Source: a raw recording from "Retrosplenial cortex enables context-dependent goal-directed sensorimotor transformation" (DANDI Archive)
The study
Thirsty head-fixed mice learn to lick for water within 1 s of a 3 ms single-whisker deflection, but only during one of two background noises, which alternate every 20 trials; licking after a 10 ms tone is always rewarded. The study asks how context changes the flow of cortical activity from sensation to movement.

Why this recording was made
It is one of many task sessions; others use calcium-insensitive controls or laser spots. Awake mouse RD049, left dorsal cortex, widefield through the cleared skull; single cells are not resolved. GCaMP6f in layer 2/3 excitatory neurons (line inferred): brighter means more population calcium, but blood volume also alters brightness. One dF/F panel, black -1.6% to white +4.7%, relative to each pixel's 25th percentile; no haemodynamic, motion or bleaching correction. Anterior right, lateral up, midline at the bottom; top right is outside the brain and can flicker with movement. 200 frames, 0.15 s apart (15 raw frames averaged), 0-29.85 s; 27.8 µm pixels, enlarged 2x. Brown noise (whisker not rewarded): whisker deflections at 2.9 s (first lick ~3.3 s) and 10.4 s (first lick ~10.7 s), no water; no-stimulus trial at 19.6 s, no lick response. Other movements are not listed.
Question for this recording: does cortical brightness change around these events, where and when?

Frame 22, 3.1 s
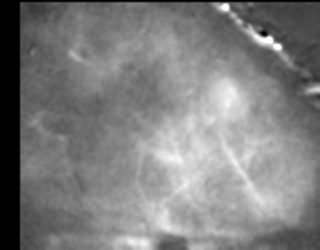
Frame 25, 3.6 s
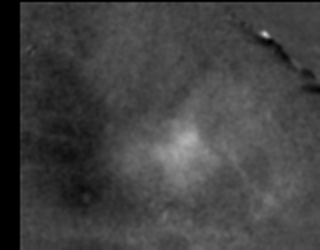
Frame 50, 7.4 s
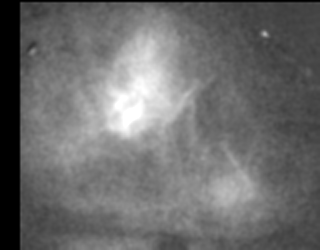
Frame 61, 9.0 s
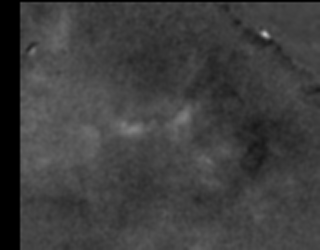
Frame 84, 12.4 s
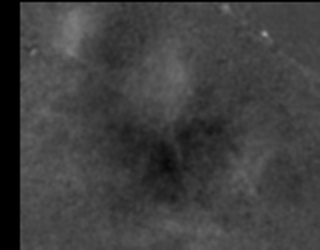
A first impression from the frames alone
Unprompted bursts may reveal a graded map: as the posterior focus moves from barrel cortex toward orofacial cortex, its frontal partner moves from medial to more anterolateral. Seen in frames: most large bursts have two foci, and the frontal one is not fixed. By eye, the barrel-centred burst (7.4 s) pairs with the most medial frontal patch. Bursts slightly farther forward (17.0, 1.65, 14.4, 12.6 s) pair with intermediate patches. The most anterior foci (27.8, 18.8, 23.85, 16.2 s) pair with the most anterolateral patch. The notes describe the pairing but not this ordered shift. Established knowledge: whisker S1 projects to medial whisker motor cortex, while face and mouth areas connect to more lateral motor cortex. Inference: self-generated activity may run along matched sensory-motor channels, so the body part involved could be read from either focus. The positions are by-eye estimates from about ten events.

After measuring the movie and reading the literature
Touch and movement areas brighten in matched pairs
In one 30-second clip from an awake mouse, a touch-area spot and a movement-area spot often brightened together in matched positions, in about 25 of 33 bursts, but whether this is a smooth map or just two linked pairs of sites could not be settled.

First, what limits this. The claim needs a test of gradient against two fixed pairs, a calcium-insensitive control, and face video. The first came out unsupportive: mixing two fixed templates reproduces the shift (p=0.26 overall, 0.23 and 0.13 within halves). The controls are not clean: each GFP clip reaches nominal event-level significance in one of two versions (p=0.027, 0.049), and one passes the matched-pair test. Face video could not be examined.

What is seen. In this one clip the first reader's ordering is in the pixels: as the rear spot in touch cortex sits farther forward, the frontal spot sits farther from the midline. The strongest peaks fall in the stated order for the named bursts. Of 33 selected bursts, 25 lie close to one line and 8 do not. Correlation is -0.60 over 75 frames, beyond every circular shift, and -0.64 over the 33 bursts. It survives filter choice, omission of whisker trials and, at frame level, removal of slow signal; one frame per burst it weakens to -0.31 (p=0.049). The 'antero' part of the frontal shift is not firm. Simulated optical spill is too weak. Averaging 15 raw frames hides the order of events but does not make matched positions; the excerpt is 30 s of a long session.

Repeats. The matched-pair preference, at sites fixed from the main clip, appears in 3 of 3 other GCaMP movies. The burst-by-burst shift is partial in 2 of 3 and reversed in the third. GFP events rarely fall on the main clip's line (2/14 and 3/14 in the nominally significant versions, against 16/18), and GFP fast signals are smaller, so calcium is favoured but blood flow is not excluded.

Explanation. Matched sensory-frontal co-activation, at least as two linked pairs, is about 65% likely. Its cause is untested: cortical wiring, shared thalamic input and movement feedback all fit. Body part is inference; rear foci lie in front of the approximate whisker point.

Known work. The source paper maps spontaneous seed correlations and regional networks; I found no such ordering in the passages read. PMC11469677 already shows a reflected, about half-scale map of sensory cortex in motor cortex by tracing and optogenetics; the slope here, 0.50, is similar but along the other axis. What is left as new is seeing the ordering in self-generated bursts toward mouth territory, in one clip. Many sessions with haemodynamic correction and face video would decide between gradient and pairs.

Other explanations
1. Form of the map: two fixed channels mixed in varying strength, not a gradient. About 60% as the form. Test run: two average templates plus time-shifted residuals give mean rho -0.32 against -0.44 observed (p=0.26); within the rear half -0.04 against -0.20 (p=0.23); within the front half -0.03 against -0.34 (p=0.13). The null is not rejected. Frontal y is also bimodal. For a gradient: within-clump trends of -0.38 to -0.57 (rear) and -0.16 to -0.42 (front) with other selections, not tested against this null.

2. Blood flow, movement or vessels: about 20% as main cause. For: nominal GFP event effects and one GFP pair effect, GFP seed maps with structure. Against: fast frame-level result in the main clip, smaller GFP fast signal, GFP events rarely on the same line (0/11, 3/14, 2/14, 4/18), GFP frame-level p 0.13-0.62. Neurally driven blood flow could follow the same map.

3. Optical spread or filter bias: about 5%. Simulated spill gave mean +0.28, -0.08, -0.20 (minimum -0.37) against about -0.6.

4. Chance or selection in a short clip: about 10%.

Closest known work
PMC11469677 (opened, keyword passages): nearest. Awake transparent-skull widefield plus axon tracing: more lateral sensory sites map to more anterior motor sites, a mirror-reflected map at about half scale (L2/3 axons r=0.89, slope 0.57; optogenetic L2/3 r=0.52, slope 0.50); it cites Ferezou 2007, Matyas 2010 and Mao 2011 for whisker somatotopy in frontal cortex. Same: ordered S1-frontal map and scale. Left as new: the ordering in self-generated single bursts, along the antero-posterior sensory axis, toward orofacial cortex.

PMC4909937 (opened, passages): awake GCaMP seed maps give separate frontal islands for barrel and hindlimb seeds; little such connectivity in GFP. Same coarse matching, no burst test. Cites Vanni & Murphy 2014 (not opened), a lead.

PMC5328594 (opened, passages): barrel spikes link to barrel plus motor cortex; spontaneous maps reflect axonal projections. Mohajerani 2013 cited, not opened.

PMC6120881 (opened, passages): topographically related S1 and M1 are reciprocally connected; anatomy.

PMC5648115 (opened, passages): awake regional functional connectivity; not this shift.

PMC5938399 (abstract only): L2/3 whisker S1 projects to wM1/2.

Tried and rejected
Went against the reading: two-channel null not rejected (p=0.26, 0.23, 0.13). Event-level shift nominally significant in one version in each GFP clip (p=0.027, 0.049); my first draft wrongly said no burst-level effect in GFP. GFP clip 16214173 also passes the pair test (p=0.005) and the grid seed-map rank test (-0.56, p=0.022); GFP 16214423 also passes the grid test (-0.39, p=0.049), while GCaMP clips 16214720 (-0.11, p=0.36) and 16214543 (-0.18, p=0.24) fail it, so that statistic is non-specific. 16214765 events run the other way (+0.20, +0.50). 16214543 shows no shift with a check thresholds (-0.06, +0.11). Main clip fast events drop to -0.31 (p=0.049) or -0.44 (p=0.07). Forward shift of the frontal focus inconsistent. Lateral-to-anterior axis has the published sign but includes zero (-0.24 [-0.51,0.03]). Eight of 33 events off the line.

Rejected as sole cause: repeated frames, none; spill and filter choice; whisker-trial responses; slow signal (frame level).

Raw processing: 15-frame averaging hides order within 0.15 s and could merge two successive bursts, but cannot by itself create matched positions; per-pixel percentile subtraction is static; one 30 s excerpt of a 627,333-frame session may not represent it. Not run: face video, haemodynamic correction, many sessions (not available here).

